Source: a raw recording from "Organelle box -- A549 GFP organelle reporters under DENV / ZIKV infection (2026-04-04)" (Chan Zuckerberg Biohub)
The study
Live A549 human lung adenocarcinoma cells, each well carrying one GFP-tagged organelle marker, were imaged in 3D every 6 h on a spinning-disk confocal, either uninfected or infected with Dengue or Zika virus. For this marker there is one well per condition, with 9 fields each; fields of one well may overlap and are not independent replicates.

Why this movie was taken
It is one field of the Zika virus well (C6), part of a collection comparing organelle markers across the three conditions. It was not chosen for what it shows and may be uneventful. Left: GFP-tagged RPL36, a marker for ribosomes, as a maximum projection that may not span the cells' whole depth (gamma 0.7, fixed contrast; the brightest parts can saturate). Right: label-free phase of the same field, one plane. No channel reports which cells are infected. There are only 5 frames, at 0, 6, 12, 18 and 24 h after the first; filming began a few hours after virus was added, dose not given. Scale 0.352 µm per pixel. Cells can move, divide or detach unseen between frames. Bleaching, drift and focus are uncorrected.

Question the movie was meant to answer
In a well given Zika virus, do the RPL36 signal and the cells' appearance in phase change over 24 h, and if so how and when?

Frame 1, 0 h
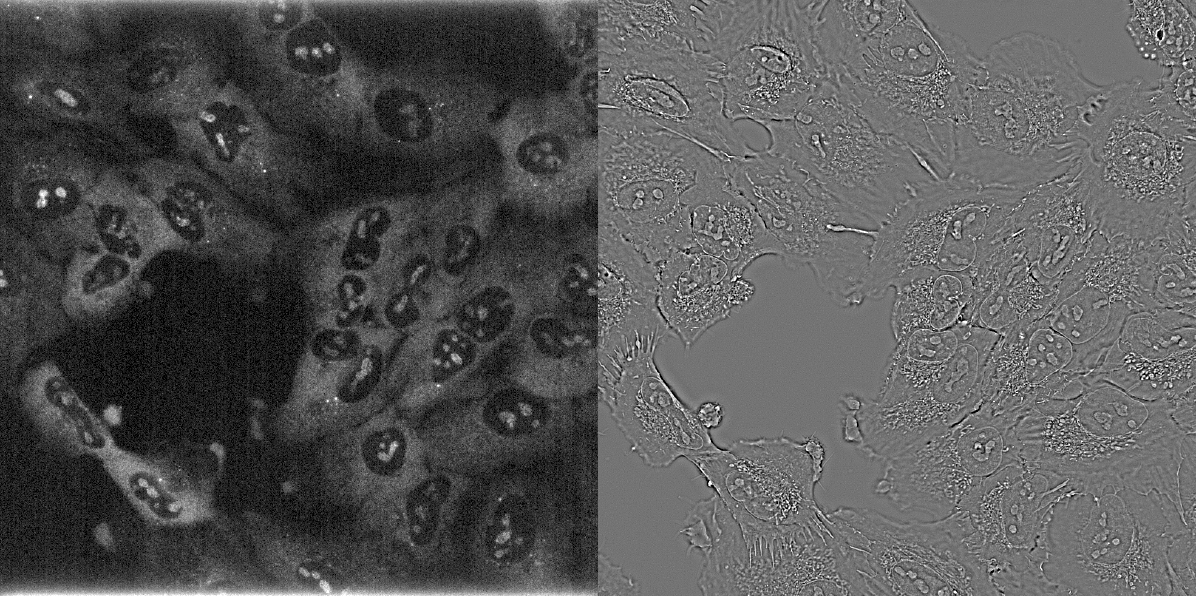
These A549 lung epithelial cells are making ribosomes and sending them out to translate. RPL36 is a protein of the large ribosomal subunit: it is made in the cytoplasm, imported into the nucleus, built into pre-60S particles in the nucleolus, then exported. GFP-RPL36 shows both ends of that route, in bright nucleoli, usually several per nucleus, and in a diffuse cytoplasmic pool, with a dark nucleoplasm between them, as expected if particles in transit are comparatively dilute. The tag cannot tell translating ribosomes from idle subunits or free protein.

Zika virus brings a positive-strand RNA genome that must be translated by host ribosomes at the ER, and in other work infection remodels the ER, represses host translation and can kill cells. The test is whether nucleolar or cytoplasmic RPL36 shifts as infection proceeds.

For now the layer looks healthy. Cells are spread and attached around an open gap, with ruffled free edges, intact nuclei and granules, probably lipid droplets and other vesicles, clustered around them. A small rounded body beside the gap may be a dying cell or a fragment. Cytoplasmic brightness differs between cells, probably through expression and thickness. Nothing yet identifies an infected cell, which fits the early hour.

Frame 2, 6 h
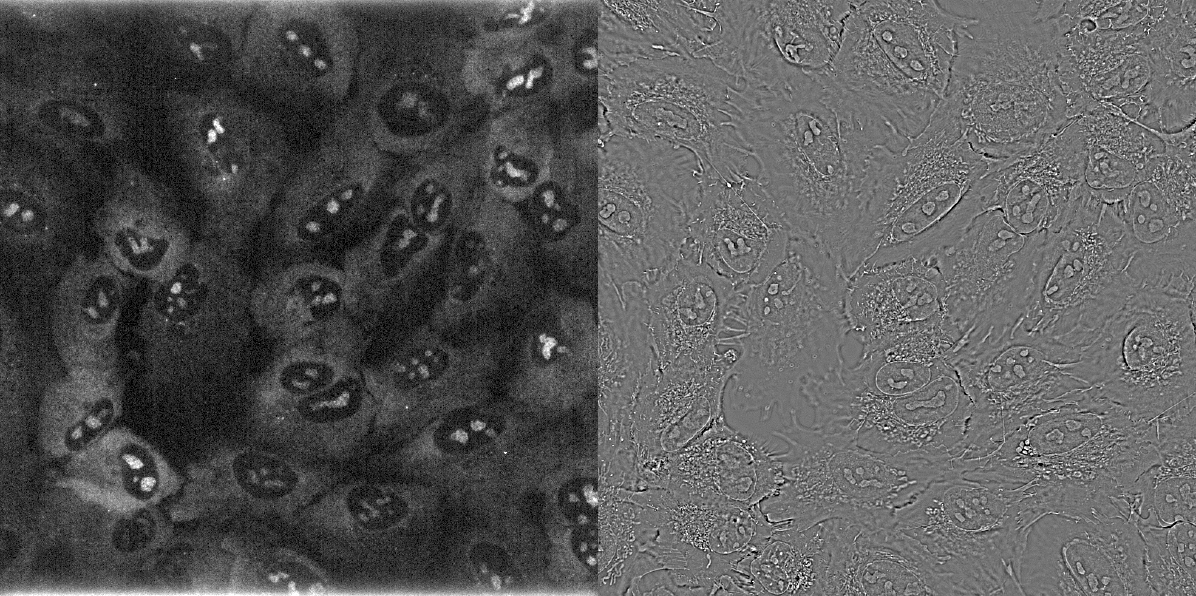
The A549 cells are closing the gap, behaving as motile, well-attached epithelial cells. Open ground has fallen from about a seventh of the field to a small remnant. One cell, probably from the upper margin, now has its nucleus inside the former opening, and around it lies a thin, flat sheet that is clear in phase but carries only faint RPL36, as expected where little cytoplasm lies under each point. The movement probably relies on actin-driven protrusion and traction; division could also have contributed unseen. Uninfected fields close their gaps too, so this needs no virus.

RPL36 keeps its nucleolar and cytoplasmic pools, but their balance has shifted modestly. Nucleoli are somewhat brighter, while cytoplasm around the nuclei is dimmer by about a sixth, on both sides of the gap. Bleaching alone would not brighten nucleoli. Spreading could thin the cytoplasm, and increased ribosome assembly or slower pre-60S export could enrich nucleoli, but focus and cell turnover in the field also fit.

Nuclei remain intact, and I see no widespread rounding or detachment. This gives no clear sign of Zika damage yet, though infected cells could look normal at this stage.

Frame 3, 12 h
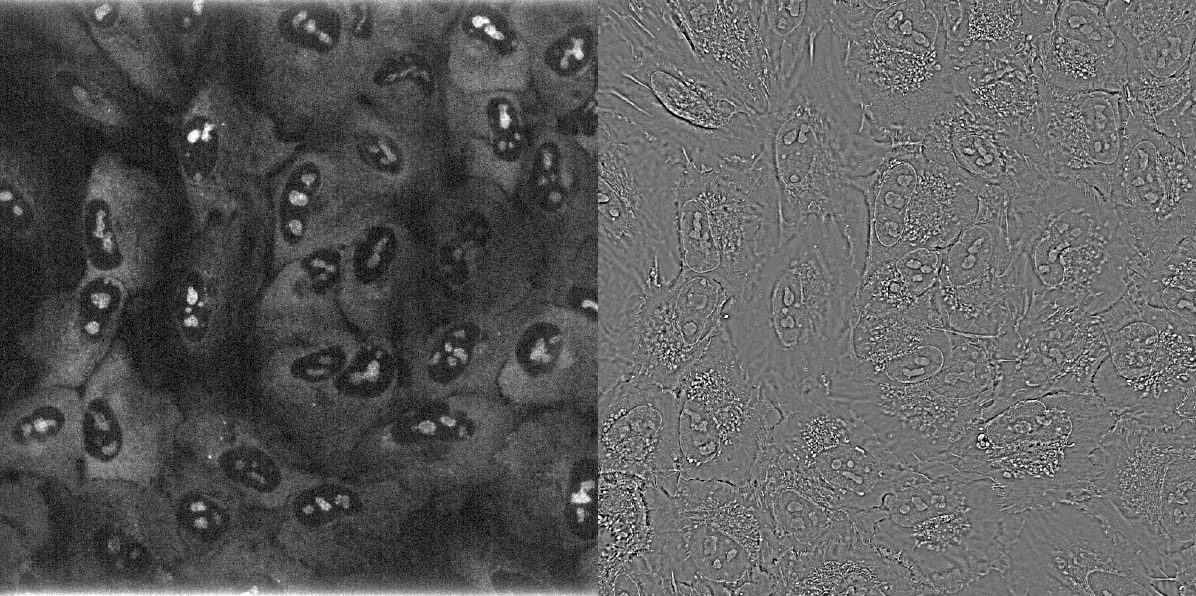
The A549 cells have closed the gap. The cell whose nucleus had already entered the opening by 6 h now occupies it: its nucleus has elongated, and its thin cytoplasm gives faint RPL36 around bright nucleoli.

Cytoplasmic RPL36 is brighter in several neighbours, including those left of the gap, so the dimming at 6 h has not continued. Nucleoli are brighter again on average, giving no sign that ribosome assembly has collapsed, although retained RPL36 does not measure assembly rate.

A more interesting hint is that perinuclear granules have become coarser or denser, often packed on one side of the nucleus; coarsely textured areas cover roughly 9% of the cell layer, up from about 3% at 6 h. In other work Zika replication vesicles gather on one side of the nucleus in A549 cells (PMC13288479), but one-sided granules were already present in some cells at 0 h and occur in uninfected fields, so the Golgi-centrosome region or migration polarity could look the same. A few RPL36-poor bodies lie beside nuclei. One has its own outline and dense nucleolus-like bodies in phase, so it is probably a nuclear lobe or second nucleus; another, inside a granule cluster, could be a micronucleus or an organelle. I see no widespread rounding or loss.

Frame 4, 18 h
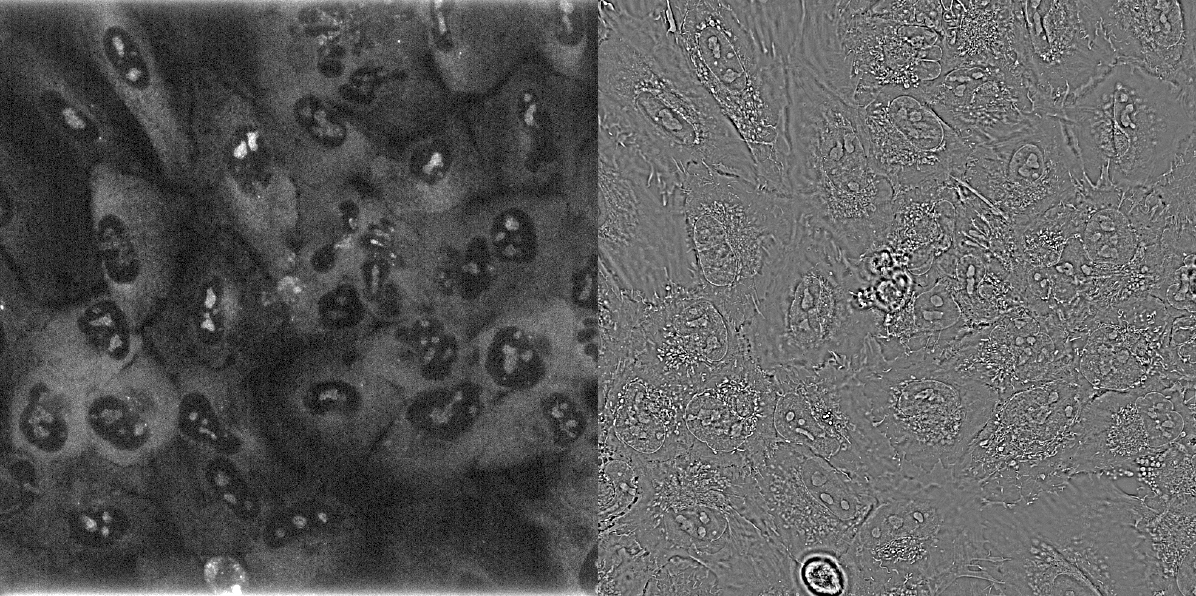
Individual A549 cells are now being damaged while the layer as a whole holds. Beside the former gap, a cluster of blebbed bodies carrying uneven RPL36 has appeared, probably fragments of a dying cell. At the lower edge, one cell has rounded up, which could mean death or mitosis. Elsewhere the change is quieter but broader: coarse granules now texture about 15% of the cell layer, up from 9% at 12 h, and the rise persists when the fragments and rounded cell are left out. Three uninfected fields reach only 7 to 8% at this time. Accumulating vesicles, lipid droplets or remodelled membranes could all produce it.

Near the cluster and at the upper edge, cells contain compact RPL36-poor bodies, some without clear nucleoli, and bright specks. Several have smooth envelope-like outlines in phase, so they are more likely nuclear lobes or micronuclei than organelle masses. Uninfected cells show similar bodies, so they are no signature of Zika.

Nucleoli have dimmed relative to the cytoplasm in many cells, by about a third on average, but stay bright in the gap-filling cell and its upper neighbour, so uniform bleaching is not enough to explain it. Less ribosome assembly, faster export or focus could contribute. Cytoplasmic RPL36 persists, even brightly at lower left, giving no sign of general ribosome loss.

Zika-driven death is plausible at this hour, but ordinary turnover could produce so few dying cells.

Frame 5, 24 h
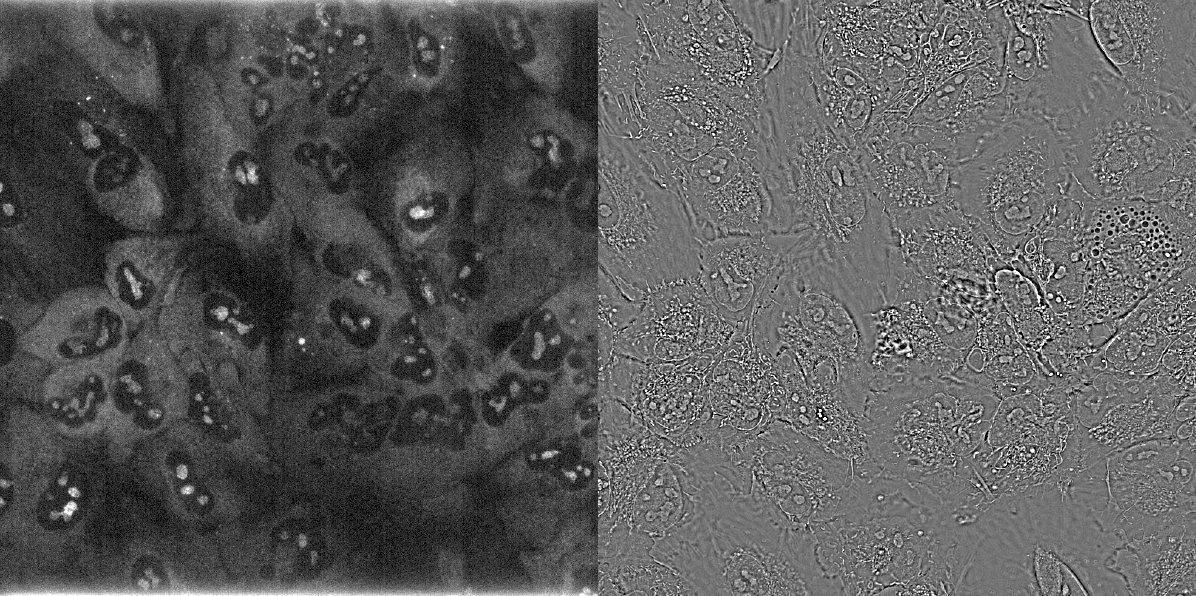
Most A549 cells stay attached with RPL36 in nucleoli and cytoplasm, but the layer is now visibly stressed. Coarse granules texture about a fifth of it, against 15% at 18 h and 6 to 11% in three uninfected fields at this time. One cell at the right is packed with round vesicles about 2 µm across that were absent at 18 h. Its RPL36 is diffuse, with no distinct nucleus or nucleoli, although a nucleus with clear nucleoli lay there at 18 h. If this is the same cell, its nucleus has broken down or left the imaged depth. In other work Zika causes ER-derived vacuolation (PMC9555206); swollen endosomes or another form of death also fit. The vesicles have the opposite phase contrast to dense nucleoli and granules, which favours fluid-filled vacuoles over lipid droplets unless focus inverts it.

Several nuclei are lobed, bent or subdivided. A crescent at left cups a granule-packed region where RPL36 is about a third lower than in the surrounding cytoplasm. A juxtanuclear organelle mass or viral factory could do this, but uninfected cells also bend and lobulate their nuclei around granule clusters.

The blebbed fragments have given way to coarse granular clumps, probably debris being cleared or engulfed. The rounded lower cell is gone; it may have detached, divided, respread or left the field.

Nucleoli are bright again in several lower cells, so the 18 h dimming was not a sustained decline, and cytoplasm at lower left remains among the brightest. RPL36 shows no uniform response over 24 h.

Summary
A549 cells build ribosomal subunits in their nucleoli and export them to the cytoplasm for translation. RPL36 marked both pools throughout in most cells, with the nucleoplasm staying dim. At 0 h the cells were spread around open ground. By 6 h a cell and flat, RPL36-faint sheets had almost closed the gap, and by 12 h it was covered, probably by migration and spreading. Nucleoli brightened on average at 6 to 12 h, dimmed in many cells at 18 h, and were bright again in several at 24 h. Around the nuclei, cytoplasmic RPL36 dipped by about a sixth at 6 h, recovered by 12 h and then held.

The steadiest change was in phase. Coarse granular texture, mostly around nuclei, rose from about 3% of the cell layer at 6 h to 9, 15 and 21% at 12, 18 and 24 h. Outright damage came late and in few cells: blebbed fragments and one rounded cell at 18 h, then granular clumps and one vesicle-packed cell without distinct nucleoli at 24 h. Several nuclei were lobed or bent. Most cells stayed attached and kept distinct nucleoli.

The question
RPL36 changed in individual cells, but not in one sustained direction: nucleolar brightening and dimming were uneven and reversible, nucleolar levels also drift in uninfected fields, and focus, bleaching or cell turnover could contribute. No general loss of ribosomes is apparent. Phase changed more clearly. Gap closure between 0 and 12 h is ordinary epithelial behaviour, since uninfected fields do it too. The coarsening that follows is more specific: at 24 h it covers 21 to 22% of the cell layer here and in two other Zika fields, against 6 to 11% in three uninfected ones, including one whose gaps also closed by 12 h. Debris clumps appear at 24 h in all three Zika fields and in none of those uninfected fields. In other work A549 layers begin to change shape about 24 h after Zika infection (PMC9431523). Infection therefore fits, but with one well per condition, fields that may overlap and no infection marker, a well effect cannot be excluded.

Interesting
First, one cell at 24 h is packed with round vesicles about 2 µm across and has no distinct RPL36 nucleus or nucleoli. They could be ER-derived vacuoles like those Zika induces in other work or swollen endosomes; their phase contrast, opposite to dense nucleoli, makes lipid droplets less likely. The vesicles are clear; their origin is not. ER, endosome and lipid markers with viral envelope staining, imaged every few minutes, would separate these.

Second, granules coarsen around many nuclei from 12 h, and at 24 h one crescent nucleus cups a granule-packed, RPL36-poor region. Zika replication vesicles cluster on one side of the nucleus in A549 cells (PMC13288479), but lysosomes, lipid droplets or the Golgi region could do the same. Lobed and subdivided nuclei also occur in uninfected fields, so nuclear shape alone says little. I am moderately sure the coarsening goes with the Zika well, but unsure what the granules are. Double-stranded RNA, lysosome, lipid and lamin staining, in replicate wells, would test this.

Third, the cell that filled the gap kept bright nucleoli beside faint cytoplasm at 12 and 18 h, even as many neighbours' nucleoli dimmed. Thin spreading probably explains the cytoplasm; higher ribosome assembly could explain the nucleoli. Confidence is low. Tracking with a volume marker and nascent rRNA labelling, in uninfected gap-closing cells too, would test this.

